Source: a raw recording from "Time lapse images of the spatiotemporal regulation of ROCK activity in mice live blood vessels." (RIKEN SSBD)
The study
Subcutaneous arterioles of living mice were imaged by two-photon microscopy before and after focal laser ablation. Mice carried a FRET biosensor for ROCK, ERK or PKA, or a calcium sensor in smooth muscle; some were given fasudil, hexamethonium, atropine or PBS.

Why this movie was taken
It is one of several hexamethonium recordings, kept alongside control, fasudil and atropine ones. Hexamethonium blocks ganglionic nicotinic receptors; it was presumably given beforehand, dose unknown. There is one panel and one optical plane, 186 x 74 µm (0.290 µm/pixel). Grey sums two near-identical emission channels, probably a widely expressed FRET biosensor (label not recorded); it shows structure, not enzyme activity. The 125 frames are 1.26 s apart, 0 to 156 s. Frames 1-25 are baseline; 26-50 are black, with no images. Ablation is inferred to fall in this pause, possibly with more than one shot; imaging resumes at frame 51 (63 s). The saved target, presumably the ablation site, is 38% across and 62% down. Frames average two raw frames, smoothed, without motion or focus correction, so the plane may shift. Oblique streaks in the lumen are probably moving blood cells.
Question the movie was meant to answer (inferred): with hexamethonium, how does the arteriole compare before and after ablation, near the target and farther away, and over what time?

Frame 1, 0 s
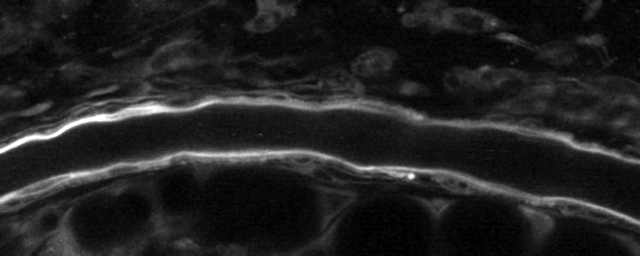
The system is a small subcutaneous arteriole running through fat. Its wall, an endothelial lining wrapped by probably a single layer of smooth muscle, encloses an open lumen roughly 12-15 µm across, depending on the stretch. The lumen is dark because plasma carries no sensor. The large dark rounded bodies along one flank are adipocytes, whose lipid excludes the sensor from all but a thin rim of cytoplasm, and the scattered cells on the other side are probably fibroblasts and macrophages.

In arterioles generally, smooth muscle sets the diameter: calcium activates myosin light-chain kinase, while ROCK restrains myosin phosphatase and so sustains contraction. Sympathetic nerves add tone. Hexamethonium blocks transmission through autonomic ganglia, removing centrally driven input and ganglionic reflexes, but it should spare the muscle's own contractile machinery and signals passed between wall cells. Ablation, probably aimed at the fat-side wall, therefore asks whether constriction and its spread need ganglionic relay.

For now the vessel is uninjured and patent: both walls are continuous, the calibre varies only gently, and no segment is pinched. The shallow undulations could reflect modest tone or simply wall shape. One frame cannot show how relaxed the muscle is, and brightness differences along the wall do not report ROCK activity.

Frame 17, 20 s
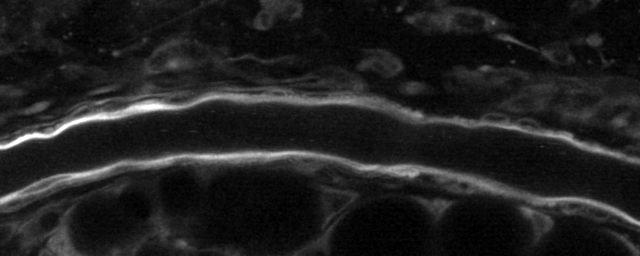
The arteriole holds a nearly steady calibre through this stretch of baseline, so its smooth muscle is probably keeping force and transmural pressure close to balance. The lumen averages about 13-14 µm and gains only about half a micron by 20 s. No travelling constriction or rhythmic vasomotion stands out, although 20 s is too short to exclude slow cycles. That quiet fits ganglionic block: in ear arterioles of conscious mice, hexamethonium abolished nerve-driven vasomotion and dilated the vessels, but vasomotion was also rare under anaesthesia alone (PMC4188025). The wall undulations deepen and flatten within seconds and come back at nearly the same places, which fits the tissue rocking through the imaging plane better than shifting contractions.

Brief streaks keep appearing at new places in the lumen, consistent with labelled blood cells or platelets moving through a perfused vessel. By 20 s the bright spot in the fat-side wall has faded and nearby perivascular cells show slightly different profiles, so the plane has probably shifted, which limits how finely calibre can be read.

The arteriole shows no spontaneous narrowing under presumed hexamethonium, but this cannot tell us how much tone ganglionic block removed.

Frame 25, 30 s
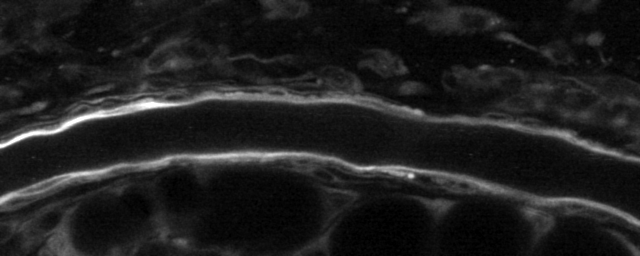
The arteriole ends its baseline slightly wider than it began: averaged along the vessel, the lumen has grown from about 13.2 to 14.5 µm in 30 s, most of it in the last 10 s and in every segment. Its smooth muscle may be relaxing a little, or the plane may be drifting toward the vessel's midline, since nearby perivascular cells also change profile. Both walls are continuous and no segment narrows, so 12-16 µm, depending on the segment, is the reference for judging any response after the pause. Fine streaks still come and go in the lumen, consistent with continued perfusion.

The wall's contour varies from frame to frame. On the side away from the fat, its stepped profile is pronounced at 26 s and smoother by 30 s, while thin adventitial cell profiles just outside appear and blur. The bright spot in the fat-side wall has also returned. Such reversible changes, over about a second, fit breathing or pulse moving the tissue through the plane better than contraction or relaxation of muscle cells, so the depth of the undulations is a poor gauge of tone.

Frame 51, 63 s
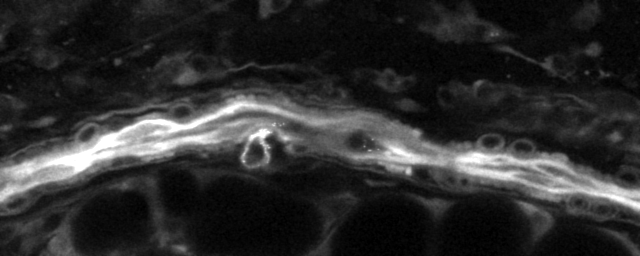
During the unseen pause, the arteriole constricted along the whole field, from a lumen of about 15 µm to narrow slits between folded walls. Circumferential smooth muscle has probably shortened, pushing the surplus endothelial lining into the bright lengthwise folds. Round, dark-centred profiles now bulge along both outer flanks; they are probably muscle cells cut across, shortened and thickened around nuclei that hold little sensor. The neighbouring adipocytes keep their outlines, so a shift in plane alone is a poor explanation. The brighter wall fits crowded cytoplasm and does not show ROCK activation.

A ragged bright ring in the fat-side wall marks the probable ablation wound, likely heat-damaged tissue around a cavity. Constriction reaches both ends of the view, up to about 110 µm away, so injury probably triggered a spreading signal. If the hexamethonium block was effective, ganglionic relay is not required; conduction between wall cells, diffusing mediators or local nerve-terminal release remain possible. Onset and spread went unrecorded.

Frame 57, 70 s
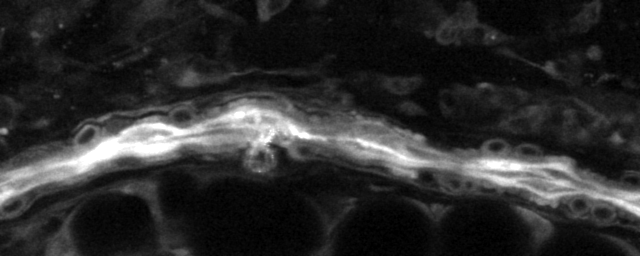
The arteriole goes on closing beside the wound, so its smooth muscle was probably still shortening there when imaging resumed. At 63 s a dark pocket about 6 µm across, probably residual lumen, remained some 30 µm along the vessel from the wound. It was gone by 64 s, and by 67-69 s the facing endothelial linings had drawn into one thin bright seam running toward the wound. The wound ring barely changes through 69 s, which favours real closure, though local tilting of the vessel could contribute.

Bright specks, possibly platelets or ablation debris, linger in this closing stretch for several seconds instead of streaking past, consistent with stalled flow. Farther away, the folds and rounded muscle profiles persist, so constriction is being held without visible relaxation.

By 70 s the wound ring looks partly filled while distant perivascular cells also change, so a plane shift is likelier than sealing.

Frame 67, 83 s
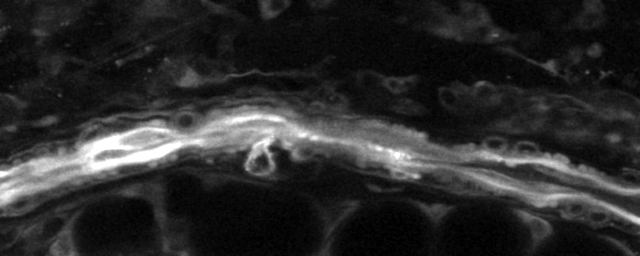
The arteriole begins to reopen far from the wound while the wounded segment stays shut, so the constriction now depends on distance. Around 77-79 s the pressed-together endothelial linings part at the end of the view farthest from the wound. By 83 s they enclose a continuous dark lumen, about 4-5 µm wide, reaching back to roughly 50 µm from the wound. On the wound's other side, a small slit also widens between folds.

The adipocytes stay in place, favouring real opening over a plane shift. The rounded muscle profiles outside the reopening stretch remain and move little, so the muscle has probably eased only partly, letting blood pressure push the linings apart and smooth their folds. The inward progression could reflect pressure entering from that end, or weaker contraction farther away.

Bright specks gather where open lumen meets closed, possibly blood cells or platelets held at the block. The wound ring looks hollow again, supporting a plane shift rather than sealing at 70 s.

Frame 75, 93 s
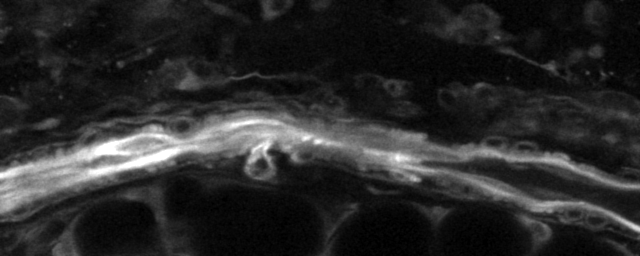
The arteriole keeps reopening far from the wound, but the open stretch widens rather than lengthens. Its lumen grows gradually from about 4-5 µm to 7-8 µm, roughly half the baseline diameter, while the tip stays about 50 µm from the wound. The endothelial lining's inner folds thin out as it widens, and the fat-side wall and its rounded profiles shift outward by about 1-2 µm. The fat beside this segment moves outward by about 1 µm too, so the widening wall is probably pushing soft tissue aside, although the wound ring drifts the same way and some of this is whole-tissue movement. The widening lumen still suggests that muscle is lengthening under pressure, in addition to the lining unfolding.

The stationary tip suggests stronger contraction, or a plug, toward the wound; bright specks still sit there and along the closed seam, consistent with trapped blood cells or platelets. If ganglionic block holds, this difference in recovery does not need ganglionic relay, and a persisting local mediator or direct muscle damage could explain it.

On the wound's other side, the slits narrow again, so their earlier widening was not sustained recovery. Plane shifts may contribute, since the rounded profiles sharpen and blur between frames.

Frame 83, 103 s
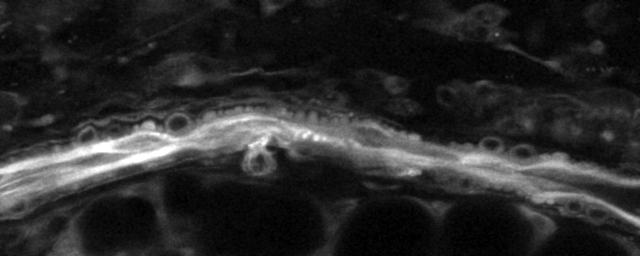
The arteriole constricts again in the segment that had been recovering, so the far reopening was a transient relaxation. The lumen 60-85 µm from the wound begins to narrow at about 97 s and is shut by 103 s. Beyond 85 µm it stays 7-8 µm wide until about 100 s and falls to about 5 µm by 103 s. The closure therefore sweeps away from the wound at roughly 8-10 µm/s, and the open tip retreats from about 50 to about 75 µm from it; beyond that, a narrower, fold-filled lumen persists. A signal spreading outward along the wall could give this order, but so could a lumen that was already narrower nearer the wound.

Smooth muscle is probably shortening anew: both walls move inward by about 2 µm, lengthwise folds of lining return, and the flattened dark-centred profiles outside become rounder. A fall in pressure could also collapse the lumen, but would not readily explain that rounding. The fat beside the segment is drawn inward by about 2 µm with its wall, while fat nearer the wound moves about half as far, as expected if the contracting vessel tugs on its surroundings.

Renewed calcium activity in the muscle, or mediators from injured tissue or trapped platelets, could drive this. If the block holds, ganglionic relay is not needed for recurrence either. The wounded segment remains shut.

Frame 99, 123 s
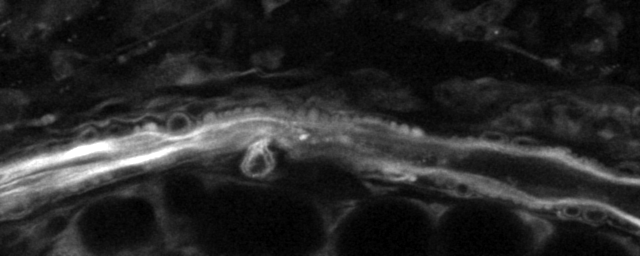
The far arteriole relaxes a second time, and a little more fully, so constriction there has alternated with dilation. It first finishes closing, with infolded linings filling the lumen at 107-109 s. A lumen then opens along most of the far segment within about 3 s, by 113 s, and widens to about 8-9 µm by 123 s, still below its 14-16 µm baseline.

The muscle is probably lengthening, because both walls move outward by about 2-3 µm, lining folds smooth out and the dark-centred profiles flatten from circles to ellipses; the fat beside it is pushed back outward by about 2 µm. Roughly 34 s separates the two openings. Oscillating muscle calcium could do this, but returning pressure could too, and two cycles do not establish a rhythm. If the block holds, the alternation does not need ganglionic relay.

Recovery now reaches closer to the wound. From about 115-118 s the closed seam breaks into separate specks and the walls part around them, and by 123 s a hazy lumen about 6-7 µm wide extends to 45-60 µm, with a fainter gap nearer still. The earlier limit near 50 µm was therefore not fixed. Specks spreading out as the seam opens fit blood cells or platelets released from a squeezed lumen. The vessel beside the wound and on its other side remains shut apart from narrow slits.

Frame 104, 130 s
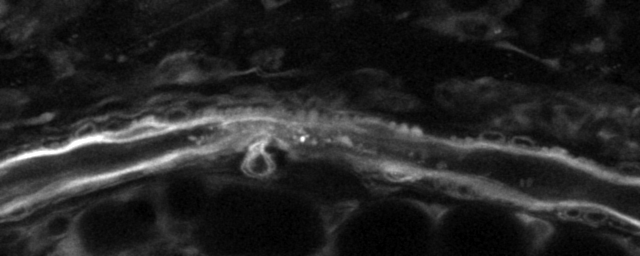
The arteriole now reopens abruptly on the wound's other side, which had stayed shut, apart from narrow slits, since imaging resumed. Between 125 and 128 s its walls ease apart and infolded linings shift. By 130 s the folds have pulled flat and a clear lumen about 7-9 µm wide runs to roughly 20 µm from the wound.

The linings pull apart toward both flanks while the fat alongside moves by less than 0.5 µm, so this is real opening rather than a plane shift. The clear lumen appears in under about 1.3 s, fast for muscle relaxation alone; more probably, force had already fallen until blood pressure could push the folded lining open. Bright specks collect at the new tip, consistent with blood cells or platelets stopped at the remaining block.

The far segment stays near 9-10 µm and the wounded segment remains closed. The two sides opened some 16 s apart, suggesting local control, and the zone without a clear lumen is lopsided, ending about 20 µm from the wound on this side but about 55 µm on the other.

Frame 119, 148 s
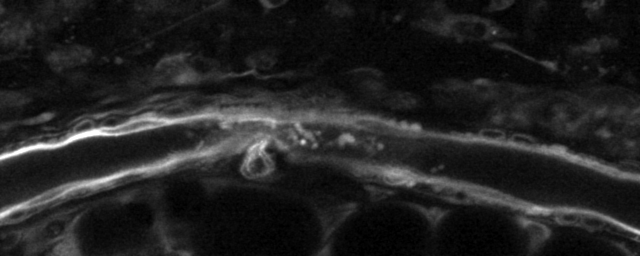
The arteriole is relaxing on both sides of the wound, so constriction is retreating toward the injury. On the side that reopened last, the stretch farthest from the wound jumps to about 11.6 µm by 132 s and stays there; that matches its own baseline of about 12 µm, so recovery there is almost complete. Nearer the wound on that side it reaches only about 10 µm, against 13-14 µm at baseline. On the other side the lumen steps up by about 1.3 µm along its whole length at 135-136 s, then creeps to about 11-13 µm, still short of its 14-16 µm. A sudden rise along a whole segment fits returning pressure more easily than muscle cells relaxing one by one. That side has stayed open about 35 s, against roughly 20-25 s before, so a regular calcium oscillation now looks less likely.

Beside the wound, a narrow pinch persists and rounded muscle profiles remain opposite it, favouring prolonged local contraction or injury. The lumen now partly opens around clumps about 10-35 µm from the wound. These shift and regroup until about 137 s, then hold position, consistent with stalled platelets or blood cells, perhaps an early thrombus. Calibre is recovering, but through-flow is not evident.

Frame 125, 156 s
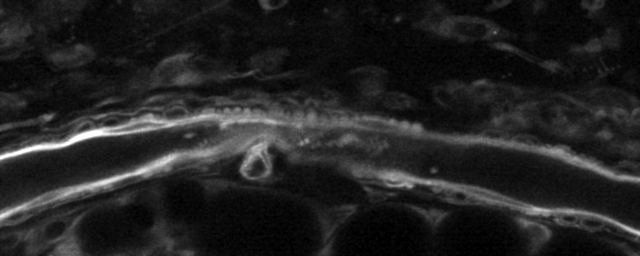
The arteriole ends the recording largely recovered at a distance and still constricted at the wound. On the side that opened last, the stretch 50-75 µm away has regained its own baseline calibre, about 12 µm. Its nearer part, at about 10 µm, and the other side, at about 11-13.5 µm, remain 15-25% below theirs. Any further widening is slight, about half a micron in 10 s, so recovery has slowed.

Opposite the wound, and reaching about 50 µm toward the far segment, the outer wall shows a row of tightly packed beads about 3 µm apart, probably circular muscle cells cut across. Fainter bumps already lined this wall before injury, including a group 38-47 µm along, so the row itself is normal wall structure. Its greater prominence now fits cells that are still shortened and thickened, but the beads do not mark a separate injured zone. They sharpen and blur repeatedly, which fits plane movement rather than twitching.

The luminal clumps hold position through 155 s, consistent with stalled flow; their dimming at 156 s, as the plane shifts, is not evidence of clearance. If the block held, neither widespread constriction nor its distance-dependent recovery requires ganglionic relay, though a comparison with controls is needed to tell whether hexamethonium altered either.

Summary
This arteriole's calibre reflects a balance between circumferential smooth muscle force and blood pressure. Through baseline (0-30 s) its lumen was 12-16 µm wide, depending on the segment, and widened on average from about 13.2 to 14.5 µm, by slight relaxation or plane drift. By 63 s, after the unrecorded interval, its whole visible length had constricted: the endothelial lining was folded, muscle profiles had rounded, and a ragged wound ring marked the probable ablation site in the fat-side wall. A residual pocket near the wound closed within seconds.

The far segment reopened from about 77-79 s, reached 7-8 µm by 93 s, constricted again from 97 to 109 s, then reopened by 113 s. The wound's other side stayed largely shut until 125-130 s, then opened abruptly; the far side stepped wider at 135-136 s. By 156 s the stretch 50-75 µm from the wound on the late-opening side was back at its own baseline of about 12 µm. The rest of the open vessel was about 10-13.5 µm, 15-25% below baseline, and a narrowed segment beside the wound held stationary clumps. Muscle therefore probably relaxed away from the injury first, but unevenly. Nearby fat was drawn in and pushed out by about 2 µm with the far wall, which favours real calibre change over plane shift.

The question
Partly answered. Compared with baseline (frames 1-25), the arteriole is nearly closed at frame 51, both at the wound and up to about 110 µm away. Distant recovery starts around frames 62-64, is interrupted at about frames 78-88, and at frame 125 is complete in one distant stretch but not elsewhere; the wounded segment recovers least. If hexamethonium was effective, ganglionic relay is not required for extended constriction or its uneven recovery. Conduction between wall cells, diffusing mediators and local nerve-terminal release all remain possible. Onset, spread and possible repeat shots fall in frames 26-50. In sibling recordings, a control vessel (190209_3b) also constricted along the whole field but was open again about 24 s after imaging resumed, and another hexamethonium vessel (200302_4b) reopened, except for a pinch near its wound, in about 20 s. Single vessels vary this much, so whether the drug changed strength or duration stays open. Enzyme activity is not shown.

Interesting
1. The far segment constricted a second time (97-109 s), with closure sweeping away from the wound at roughly 8-10 µm/s, whereas it reopened along most of its length within about 3 s. A signal spreading along the wall, arriving mediators or a pressure drop could explain it. Hexamethonium abolished nerve-driven vasomotion in mouse ear arterioles (PMC4188025), and an atropine-treated sibling vessel (200302_4c) also reclosed on one side, so neither ganglionic relay nor this drug seems needed. I am confident of the narrowing, less so of its cause. Calcium imaging with simultaneous pressure or flow measurement, in repeated vessels, would separate these.

2. The wound's other side opened within seconds (125-130 s), about 16 s after the far segment's second opening. Muscle force may have fallen until pressure overcame a critical opening threshold. The atropine vessel opened on one side just as suddenly, so the step is not peculiar to hexamethonium. Moderately sure; faster imaging with flow tracking, while pressure is varied in a cannulated arteriole, would test it.

3. Luminal clumps 10-35 µm from the wound rearrange until about 137 s and then stay put to 155 s, beside the stretch that recovers least. They may be an early thrombus releasing constrictors, or cells merely trapped by the pinch. The beads about 3 µm apart on the facing outer wall are probably muscle cells cut across; fainter bumps were there before injury, so they show thickening at most, not a new structure. The pattern is clear; cell identity and causation are uncertain. Muscle, platelet and membrane-damage labels, plus platelet depletion, would test this.

